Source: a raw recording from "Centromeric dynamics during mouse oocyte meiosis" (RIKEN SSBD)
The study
The dataset holds time-lapses on SUMO, PIAS ligases, Sgo2 and PP2A at centromeres, and on centromeric cohesion, in mouse oocytes.

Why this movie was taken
It is one of a set of oocytes expressing dominant-negative PIAS tethered to kinetochores through CENP-C. The linker is, by its name, a Rec8 fragment that can be cleaved (rec8f, as here) or cannot (nc, in companion movies). This is one raw recording, not chosen for what it shows. Left panel: fluorescence, a maximum projection of 10 planes 2.6 µm apart; green is mNeonGreen on the fusion, magenta is H2B-mCherry (chromosomes). Right panel: transmitted light, middle plane only. There are 147 frames, about 6.02 min apart, from 0 to 879 min; 0.119 µm per pixel, 30 µm field. The meiotic stage at the first frame is not recorded. Jumps of the whole field are probably re-centring by the microscope. Images are smoothed, gamma 0.8, with one fixed contrast per channel, so a weak channel may show mostly background. Bleaching is uncorrected, three frames are missing (black), and projection hides depth.

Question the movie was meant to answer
How do the chromosomes and the tethered fusion behave over time in an oocyte carrying the cleavable version?

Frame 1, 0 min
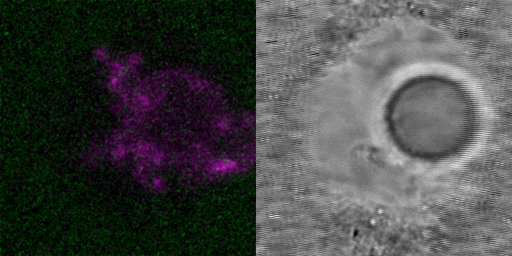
This is a fully grown mouse oocyte in prophase I. Its nucleus (germinal vesicle) is intact: transmitted light shows a smooth, granule-free nucleoplasm bounded by granular cytoplasm and holding one large, round nucleolus. An intact nucleus does not show whether the prophase arrest still holds or the oocyte is already preparing to leave it. H2B-mCherry marks chromatin that is still decondensed, wrapping the nucleolus as a faint partial shell and spreading outward in strands with denser clumps; individual bivalents cannot be told apart.

In normal meiosis, Cdk1 activation breaks down the nuclear envelope, the chromosomes condense, and a spindle aligns the bivalents. Separase then cleaves Rec8 cohesin along the arms so homologs part at anaphase I, while Sgo2–PP2A shields centromeric Rec8 to hold sister chromatids together until meiosis II. PIAS ligases attach SUMO to target proteins. Here dominant-negative PIAS is meant to disturb that activity at kinetochores through its CENP-C anchor, and the Rec8-fragment linker should, by design, let separase release it at anaphase I.

The mNeonGreen fusion forms no discernible kinetochore spots yet. Its channel shows only weak, grainy signal, slightly higher in the cytoplasm than in the nucleus, which could be background or autofluorescence. The fusion may be scarce now, or too dim for this fixed contrast.

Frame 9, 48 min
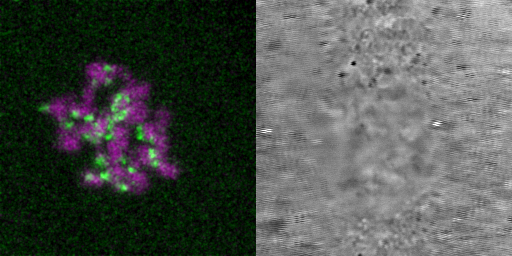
The oocyte has resumed meiosis: germinal vesicle breakdown falls between 18 and 30 min. At 18 min the nuclear boundary and large nucleolus are still present; by 30 min both are gone from the transmitted-light plane, leaving a blurred clear zone in which a round body about 3 µm wide, perhaps a nucleolar remnant, is seen at 36–42 min. Breakdown so soon means the oocyte was probably already leaving prophase arrest when recording began. Cdk1 activation, as known from other work, would drive lamina disassembly, nucleolar dissolution and condensin loading together. Accordingly, the chromatin draws in from its perinucleolar shell and strands to a cluster about 16 µm across, with thick, partly separable lobes that are condensing, overlapping bivalents.

The fusion follows: faint foci at 30 min become bright, discrete spots on the chromosomes by 42–48 min, as expected for CENP-C-anchored kinetochore loading. Breakdown probably gave a cytoplasmic pool access to centromeres, but continuing translation, stronger CENP-C binding in M phase or centromere compaction could contribute. Chromosomes are not yet aligned.

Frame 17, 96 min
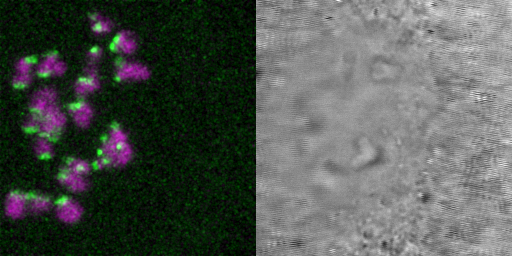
The oocyte is in early prometaphase I, and its bivalents are being pushed apart and individualised. They stay a compact cluster until 54 min. By 66 min a few sit apart at its edge, and by 78–96 min the group is loose and open, about 24 µm long, with some bivalents close to the field edge. The bodies are now smoother and better separated, so condensation has probably continued, though overlap still prevents counting 20.

In other mouse oocytes, a growing ball of microtubules carries chromosomes to its surface. That probably drives this spread, but microtubules are unlabelled, and chromosome motors or actin could contribute. Many bivalents keep their fusion spots toward the group's interior and their arms outward, as such pulling would produce. Often several spots share one side, so most bivalents are probably not yet bioriented, and no plate has formed.

The fusion remains bright at kinetochores, as expected for a separase-cleavable linker well before anaphase. Transmitted light still shows a granule-poor zone around the chromosomes.

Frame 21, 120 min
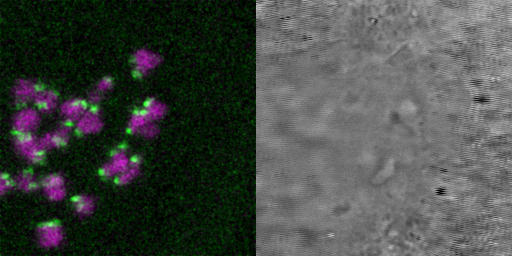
The oocyte remains in early prometaphase I. Its bivalents are still moving individually and no plate has formed, but their outward spread has peaked: the visible group reaches about 27 µm at 102 min and then draws in to about 23 µm by 120 min, still with open gaps. Some bivalents lie at or beyond the field edge, so this is only a first hint of gathering. Local rearrangement continues. Two neighbouring bivalents at the outer side close up and overlap by 114 min, and others crowd together and partly reopen inside the group. Overlap in the projection could mimic some of these contacts.

One slender bivalent carries fusion spots at opposite ends, nearly 4 µm apart at 108 min. That suggests opposing pull on its homologous kinetochores, but the stretched look is less clear by 120 min, so any such attachment may be transient. Most others still have spots grouped on one side, often facing inward. Probably the microtubule mass is not yet a well-ordered bipolar spindle, which in normal mouse oocytes takes hours to form.

Fusion spots stay bright on the chromosomes, showing no sign of release.

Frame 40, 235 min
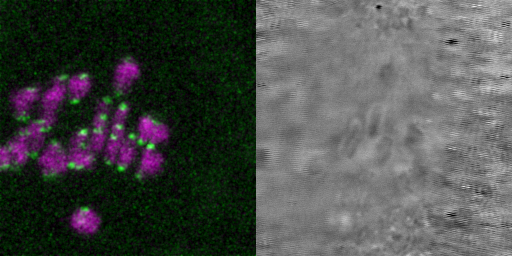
The oocyte is moving into mid-prometaphase I, and opposing forces are now stretching more of its bivalents. By 157 min, neighbouring bivalents near the middle of the group lie side by side, drawn out obliquely. The clearest has fusion spots at opposite ends, about 5 µm apart. By 235 min several slender ones run roughly parallel, some also visible in transmitted light. This shared axis suggests that the unlabelled microtubules have become more bipolar and that homologous kinetochores are being pulled toward opposite poles. Homologs remain joined, probably by chiasmata and intact arm cohesin.

Alignment is incomplete: bivalents regroup and reopen without forming a compact plate, though some lie beyond the field. One bivalent sits apart at 235 min with its visible spot facing the group, as it would if pulled mainly from one side. Others may still be correcting their attachments.

The fusion stays on kinetochores. Its spots look somewhat dimmer, which bleaching or depth could explain, so this is not evidence of linker cleavage.

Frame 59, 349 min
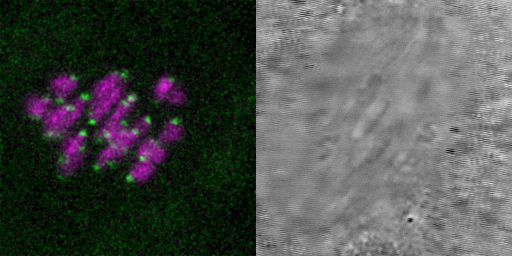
The oocyte is in late prometaphase I: its bivalents are congressing, and most of the elongated ones now share one axis. Until 289 min a few still lie apart from the group; by 313 min these outliers have been gathered in, and by 349 min all visible bivalents fit within about 19 by 13 µm. The group is still staggered, with a few separate at one side, so this is not yet a tight metaphase plate.

Transmitted light supports the bipolar spindle inferred earlier: by 313 min, faint parallel striations run along the bivalents' axis and extend beyond them, probably microtubule bundles. That axis tilts progressively, so the spindle may be turning, although whole-oocyte rotation would look similar.

More bivalents carry fusion spots at opposite ends, as expected when homologous kinetochores are pulled apart while chiasmata and arm cohesin resist; overlap can exaggerate individual lengths. Homologs have not visibly separated and the fusion remains at kinetochores, giving no sign of separase activity.

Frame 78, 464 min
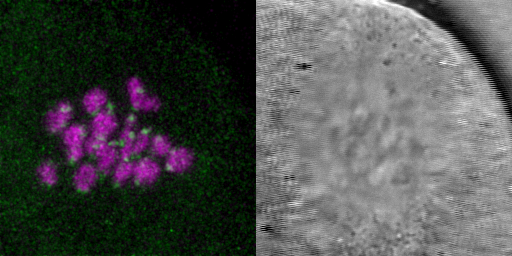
The spindle and its bivalents now lie close to one side of the oocyte surface, but this interval does not show a steady migration toward it. The cortex enters the field between 361 and 427 min while the chromosomes stay in view. The gap from the cortex to the nearest bivalent is about 11 µm at 373–397 min, about 7 µm at 421–427 min and about 9 µm again at 464 min. An approach by actin-dependent spindle migration, as known in mouse oocytes, is therefore possible around 400–421 min, but no net approach continues afterward, and rotation of the oocyte or a change in depth could produce the same shift.

Until 415 min, bivalents stay slender and parallel, with fusion spots at opposite ends, and their axis points roughly toward that cortex. By 427–464 min, most look shorter and rounder, many spots face the group's interior, and the striations have faded. Since all change together, the spindle has probably tilted toward the viewing axis, foreshortening the bivalents; lost tension or attachment remains possible. The group stays open, so metaphase alignment cannot be judged.

The fusion remains on chromosomes, though its spots are dimmer while H2B-mCherry is not. Without two separating chromosome sets, dimming alone does not show separase cleavage, but an end-on spindle could hide early separation.

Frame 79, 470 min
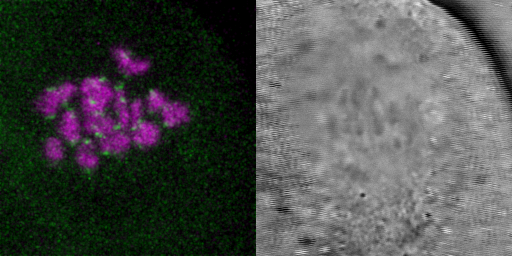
The oocyte is still in metaphase I or late prometaphase I, and opposing pull on some bivalents is visible again. In this 6-minute step, at least two bivalents in the middle of the group look slender and parallel, with fusion spots near their opposite ends. Parallel elongated bodies also reappear in transmitted light. This favours the foreshortening I suggested at 464 min, with the spindle rocking partly back into the imaging plane, over a general loss of attachment. Bivalents elsewhere still look rounded, so the change is not uniform, and one two-lobed body remains apart on the side facing the cortex.

The chromosomes shift by a few micrometres, but the cortex shifts too and the gap between them changes little. Whole-oocyte movement or re-centring probably contributes, so this step adds no clear evidence for spindle migration.

No two separating chromosome sets appear, and the fusion remains at kinetochores, giving no sign of separase activity.

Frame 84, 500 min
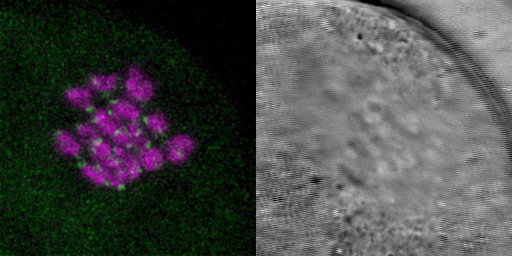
The oocyte still holds its homologs together about 8 h after germinal vesicle breakdown, while its spindle probably keeps turning. At 476 min several bivalents are slender and parallel, with fusion spots at their ends. This strengthens the case that tension was not lost. Their shared axis then swings obliquely by 488 min, and by 494–500 min most look shorter and rounder again, as if tilting toward the viewing axis. Transmitted light still shows oblique, parallel bodies at 500 min, so some bivalents probably remain stretched.

This axis now runs closer to parallel with the nearby cortex, instead of pointing toward it. Whole-oocyte rotation could contribute, and no clear migration is added.

Peripheral bivalents stand apart, one separating from its neighbour by 494 min, so a tight plate is not evident. No two chromosome sets separate, and dim fusion spots persist at kinetochores: there is no sign of separase activation. In other mouse oocytes, meiosis I lasted about 7.5 h on average from breakdown to polar body separation in one time-lapse series (PMC10239409), while segregation came 534 ± 79 min after meiotic resumption in another (PMC8629431). This oocyte is on the slow side of the first and within the second, so delay cannot be inferred.

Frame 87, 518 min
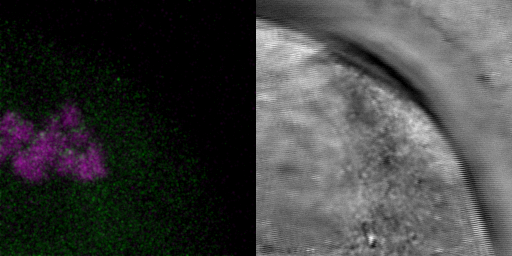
The oocyte was probably still holding its homologs together at 512 min, but I cannot judge its state at 518 min. At 506 min most peripheral bivalents keep their neighbours and fusion spots remain distinct. By 512 min the group has rearranged: bodies at its edge look longer, including one about 6 µm long on the cortex-facing side. That could be a bivalent swinging back into the imaging plane under tension, or two lying end to end. The group stays open, and no two chromosome sets have separated.

Between 512 and 518 min the cortex and chromosomes shift together, leaving part of the group outside the field. The oocyte probably moved or was re-centred, with a change in depth that also blurs both labels. Their gap does not narrow, so this is not evidence of spindle migration. Fusion spots are now barely discernible, but H2B-mCherry has dimmed too, so this is not evidence of separase cleavage. Anaphase onset in this last step cannot be excluded.

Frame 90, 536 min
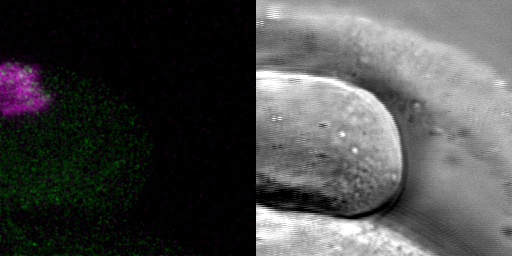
The oocyte has gone through anaphase I and is extruding its first polar body, about 8.3 h after germinal vesicle breakdown. By 524 min two chromosome sets lie more than 20 µm apart, one in a cortical bulge and one in the main cell, with a furrow starting between them. Separation was probably already under way at 518 min, hidden by depth or the field edge.

Separase has therefore presumably been activated and cut arm cohesin. Probably driven by actomyosin, the furrow deepens at 530 min; by 536 min a clear boundary sets off the rounded polar body, whose visible part is already about 17 µm across, from the oocyte, though completed abscission cannot be seen. The polar-body chromosomes draw into a compact mass, which overlies the polar body's side cortex in projection.

On outlying polar-body chromosomes at 524 min, fusion spots face away from the other set, as if kinetochores led. Spots remain at 536 min, so full release is not evident; cleavage may be incomplete, or the tag may stay with CENP-C. The field edge prevents judging segregation accuracy.

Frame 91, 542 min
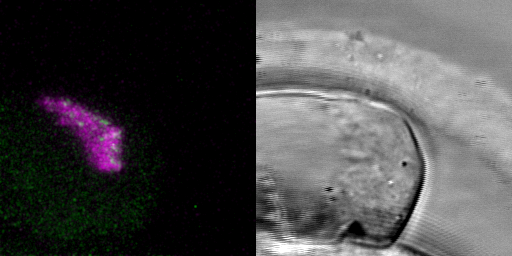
The first polar body now holds its chromosomes as one dense, elongated plate about 13 µm long. The homolog set therefore remains condensed and clustered after anaphase, with no sign of nuclear re-formation. The plate has shifted along the polar body: its leading edge is about 5 µm from the rounded tip, compared with about 11 µm at 536 min, beyond the accompanying field shift. Its trailing end still lies against the side cortex in projection, as the mass did at 536 min. The polar body has probably rotated or changed depth, or its remaining spindle has moved.

Many mNeonGreen fusion spots are distinct along the plate's outer face, away from the oocyte. This is the side where kinetochores would sit after leading chromosomes poleward. Substantial fusion thus stays on kinetochores at least 18 min after separation became visible, strengthening the case against full release. Diffuse signal in the polar body could include released fusion, an existing cytoplasmic pool or autofluorescence.

The polar body is flattened against the oocyte, with a small dark cleft between them, but abscission still cannot be judged. The oocyte's own chromosomes are out of view.

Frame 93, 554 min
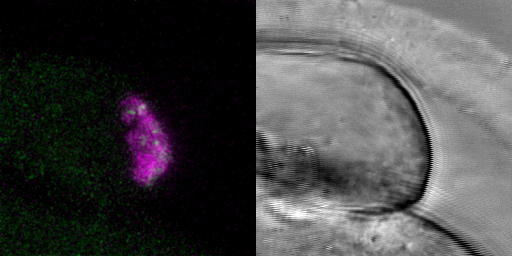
The chromosomes in the first polar body are moving up against the cortex of its rounded tip and turning to lie along it. The plate's leading edge goes from about 5 µm to about 1 µm from the tip by 548 min, while its other end leaves the side cortex; by 554 min the plate almost touches the tip, so most of the move is over in one step. The cortex shifts far less, so field drift does not explain it. A remaining anaphase spindle pushing the set outward is possible, but cytoplasmic flow or rotation of the polar body would look similar in projection.

The H2B-mCherry mass stays dense, with one end now a partly separate lobe, and shows no sign of decondensing. Fusion spots persist mostly on its cortex-facing side and in that lobe, in about the same number as at 542 min and only slightly dimmer, so the kinetochore pool is not being rapidly lost. Weak diffuse mNeonGreen signal is now seen in both polar body and oocyte, so it does not specifically indicate released fusion. The dark cleft between the two cells is no longer visible, but abscission remains unproven.

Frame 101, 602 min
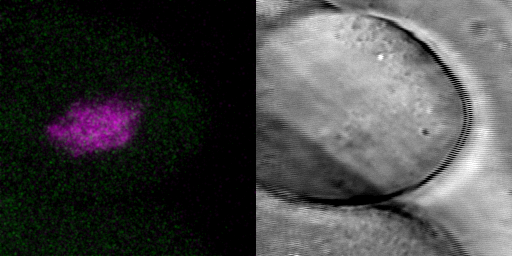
The first polar body is rounding up, and its chromosomes are leaving the cortex of its tip. Until 572 min they stay within about 1 µm of it, forming a crescent that follows its curve. The gap then widens to about 3 µm by 584 min and about 8 µm by 602 min, by which time the mass has turned through about a right angle from its position at 554 min. So the cortical contact at 554 min was transient. Loss of the anaphase spindle's push could free the chromosomes, but because the cell outline changes too, rolling of the whole polar body or a depth change is at least as likely.

By 596 min a smooth, rounded edge bounds the polar body where it meets the oocyte, consistent with relaxing cortical tension after cytokinesis; abscission remains unproven.

Fusion spots remain distinct until 584 min, about an hour after separation became visible, then fade to about half their contrast by 602 min, where few stand out. H2B-mCherry detail blurs at the same time but loses only about a tenth of its brightness. Loss this fast is unlike the slow decline expected of bleaching; kinetochores turning or blurring out of focus could explain it, and late release is possible. Release now would not match prompt cleavage at anaphase. The chromatin remains one mass, and the blur prevents judging decondensation.

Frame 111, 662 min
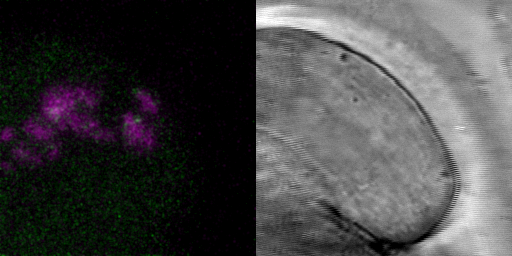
The chromosomes of the first polar body are no longer held as one mass: they are coming apart into separate condensed bodies. They remain a dense plate at 614 min, open at 620 min, and split into distinct bodies by 626–632 min. They regroup around a gap at 644 min and lie in at least two clusters by 662 min. They have clearly not re-formed a nucleus. Loss of the anaphase spindle's hold, or new microtubules pulling individual chromosomes, could cause this; tilt may exaggerate it. Blur prevents telling sister pairs from separated chromatids, so premature cohesion loss cannot be judged.

A second group enters at the field edge from 608 min and is clear at 620–626 min, with separate bodies by 626 min. It lies just beneath the polar-body boundary and is brighter in H2B-mCherry than the polar-body set, so it is probably the oocyte's own. From 638 min, edge bodies at the field limit can no longer be assigned to one cell or the other.

The polar body lies flattened along the oocyte from 608 min, so the rounding seen at 596–602 min was transient, or an effect of rolling. A few fusion spots are visible at 632–662 min, making complete release by 602 min unlikely.

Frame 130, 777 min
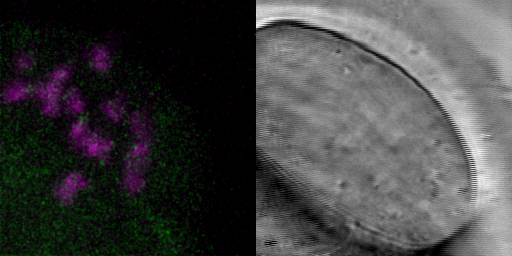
The condensed chromosomes have spread further through the first polar body, as individual bodies and small groups that no longer form a plate. At 680 min a cluster lies inside the polar body and a row of separate bodies lies along the oocyte boundary. The bodies regroup at 698 min, then open into a loose array that keeps rearranging to 777 min, when it is about 20 µm long. The polar body's outline changes little, so its deformation does not explain the dispersal. Faint parallel streaks run along the polar body's long axis in transmitted light at 674–728 min, resembling the spindle striations seen in meiosis I; they may be microtubule bundles, but microtubules are unlabelled. Such microtubules or cytoplasmic flow could move the chromosomes, and tilt alters their apparent spacing.

They remain condensed, so this compartment probably still has M-phase-like kinase activity. Overlap prevents counting, and sister pairs cannot be told from separated chromatids. By 777 min all visible bodies project inside the polar body, so the oocyte's own set is out of view.

Faint fusion spots are clearest on some bodies at 704–722 min, over three hours after anaphase, arguing against complete release by then. By 777 min they barely exceed the grain of the cytoplasm.

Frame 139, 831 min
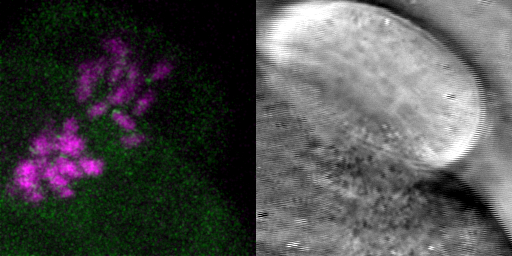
The oocyte's own chromosomes come into view, still condensed about 5 h after anaphase I, with no sign of nuclear re-formation. This is the expected meiosis II state, in which Cdk1 activity normally recovers after the first division. A few bodies appear beneath the polar-body boundary from 795 min, and by 831 min a full cluster about 10 µm across lies on the oocyte side. Rotation or a depth change probably exposed it. Its H2B-mCherry is nearly twice as bright as that of the polar-body chromosomes, and diffuse mNeonGreen is also stronger in the oocyte than in the polar body; continued translation in the oocyte or a difference in depth could explain both. The cluster is not a clear plate, but an end-on or tilted metaphase II spindle would look similar.

The polar-body chromosomes gather from their loose array by 807–813 min, then open into roughly parallel, slender bodies spanning about 13 µm. Residual microtubules could align them; tilt contributes to apparent spacing. Overlap still hides sister cohesion in both sets.

Some fusion spots stand out on polar-body chromosomes at 819 min, and several in the oocyte's set at 831 min, so complete release remains unlikely.

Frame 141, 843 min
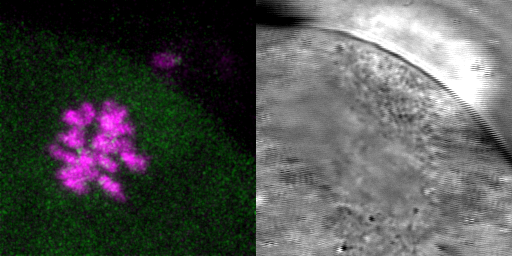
The oocyte's own chromosomes are now well separated from the polar body's, and they remain condensed in a meiosis II state about 5.3 h after anaphase I. The cluster at 831 min can now be assigned firmly to the oocyte. It lies within the main cell, about 6 µm from the nearest visible cortex in projection, as an open rosette about 12 µm across, with many bodies pointing outward around gaps. This fits a metaphase II plate seen roughly end-on, with arms splayed outward, but unaligned prometaphase II chromosomes would look similar. The smoother, granule-poor cytoplasm around them probably marks the unlabelled spindle.

The polar body has largely left the imaged volume, leaving one clear condensed body just outside the oocyte edge. Rotation, drift or re-centring would explain this better than loss of chromosomes.

At least a dozen fusion spots stand out above the cytoplasmic grain, gathered toward the rosette's interior where centromeres would lie if arms point outward, and a faint one sits beside that polar-body chromosome. Some fusion therefore remains at many of the oocyte's centromeres. Overlap still hides sister cohesion, and no second division is visible.

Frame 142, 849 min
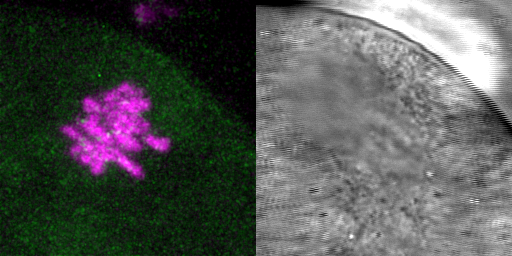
The oocyte stays in its meiosis II state: its chromosomes remain condensed in one group, with no second division. Their arrangement tightens in this 6-minute step. The cleft and central gap of the rosette largely close, while the group's overall span stays about 11–13 µm and two slender bodies still project from the side away from the polar body. This could be a plate tilting from its end-on view or chromosomes still shifting on the spindle, so it does not establish metaphase II alignment.

The group and cortex move together and the gap between them stays near 6 µm, so nothing suggests migration. The visible polar-body chromatin lies about 5 µm further along the oocyte surface relative to this group, probably because the polar body rolled or slid, though another body may have come into view.

Fusion spots persist in about the same number as at 843 min, at least a dozen inside the group, again arguing against complete release. Sister cohesion still cannot be judged.

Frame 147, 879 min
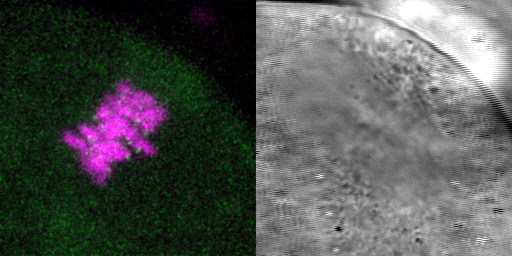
The oocyte ends the recording in a meiosis II state, about 6 h after anaphase I, and its chromosomes now look more like a metaphase II plate. The rounded group becomes a ragged oblique band by 861–867 min, about 12 µm long and 8 µm wide by 879 min. Faint striations in transmitted light at 861–873 min, and a granule-poor zone, run roughly across this band and parallel to the nearby cortex. That fits the cortex-parallel metaphase II spindle known in mouse oocytes, probably turning from its more end-on view, though some chromosomes may have been congressing too. A slender body partly detached at 855 min soon abuts the band again, while uneven edges leave alignment incomplete or hidden by tilt.

No second separation appears, as expected if cytostatic arrest holds Cdk1 active. Polar-body chromatin comes and goes, probably with depth. Fusion spots persist, several along one flank at 879 min, so the cleavable fusion was not completely lost from centromeres; sister cohesion remains unresolved.

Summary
The oocyte completed meiosis I and ended condensed, apparently in meiosis II. It began with an intact germinal vesicle, which broke down between 18 and 30 min, presumably through Cdk1 activation. Its chromatin condensed, and the fusion formed bright kinetochore spots by 42–48 min. Bivalents spread outward until about 102 min, then became stretched along a shared axis between 157 and 349 min, with spots at opposite ends. This fits a bipolar spindle pulling homologous kinetochores while chiasmata and arm cohesin resist. The bivalents probably stayed joined, on a probably turning spindle, until at least 512 min.

By 524 min, about 8.3 h after breakdown, two chromosome sets had separated, implying separase cleavage of arm cohesin. A furrow then set off the first polar body by 536 min. Its chromosomes dispersed from 620 min without re-forming a nucleus. The oocyte's own set, clear from 831 min, formed a ragged, plate-like band by 861–879 min, with no second division, as expected under cytostatic arrest.

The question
Partly answered. Bivalents congressed loosely (349 min), homologs separated and a polar body formed (524–536 min). The fusion reached kinetochores by 48 min and was not completely lost: spots lined the polar-body plate at 542 min, and at least a dozen stood out in the oocyte's set at 843–879 min. Much of the dimming came before anaphase: contrast of the brightest spots fell about 40% from 349 to 500 min, while H2B-mCherry held steady, so separase is unlikely to explain that part.

Comparison with companion oocytes hints at partial release. Within about 75 min of separation, the brightest spots kept roughly 0.5–0.75 of their pre-anaphase contrast in three cleavable oocytes (this one and two others) and 0.7–0.95 in two nc oocytes, which showed strong spots on the post-anaphase plate. The ranges overlap, only the polar-body set was visible here, and contrast is set per movie, so this is suggestive only. Two hours or more after separation, nc spots were weak too and diffuse signal had risen, so neither late weakness nor diffuse signal proves cleavage. Sgo2–PP2A could protect a Rec8 fragment held at centromeres, and which cleavage product keeps mNeonGreen is unknown. Overlap hides segregation accuracy and sister cohesion. No effect of PIAS can be assigned, since every movie compared carries the dominant-negative.

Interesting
1. Polar-body chromosomes disperse while condensed (620–777 min), over about 20 µm. The observation is firm; the cause is not. It begins about 100 min after separation, and in four companion oocytes the oocyte's own compact plate opens into separate bodies about 80–105 min after separation. The polar body may therefore be entering prometaphase II on a similar schedule, perhaps on microtubules, as faint streaks there suggest. Labelled microtubules and a Cdk1 sensor, in control oocytes too, would test this.

2. The oocyte enters anaphase I late, without a tight plate having been seen. It took about 8.2 h from breakdown, against about 5.9–6.8 h in four companions of both linker types and a published mean of about 7.5 h from breakdown to polar body separation (PMC10239409). Bivalents remained apart at 500–512 min. Slow congression with checkpoint delay could explain this, but it is one oocyte, and tilt could mimic misalignment, so confidence is low. Full-depth imaging with kinetochore tracking, a Mad2 reporter and oocytes without dominant-negative PIAS would help.

3. The oocyte's chromosomes form a rosette at 843 min and a band by 861–879 min, about 5.3–6 h after anaphase I. The change is clear, but spindle rotation explains it at least as well as late congression. Labelled spindle poles in three dimensions would separate these, and chromosome spreads would show whether sisters are still paired.

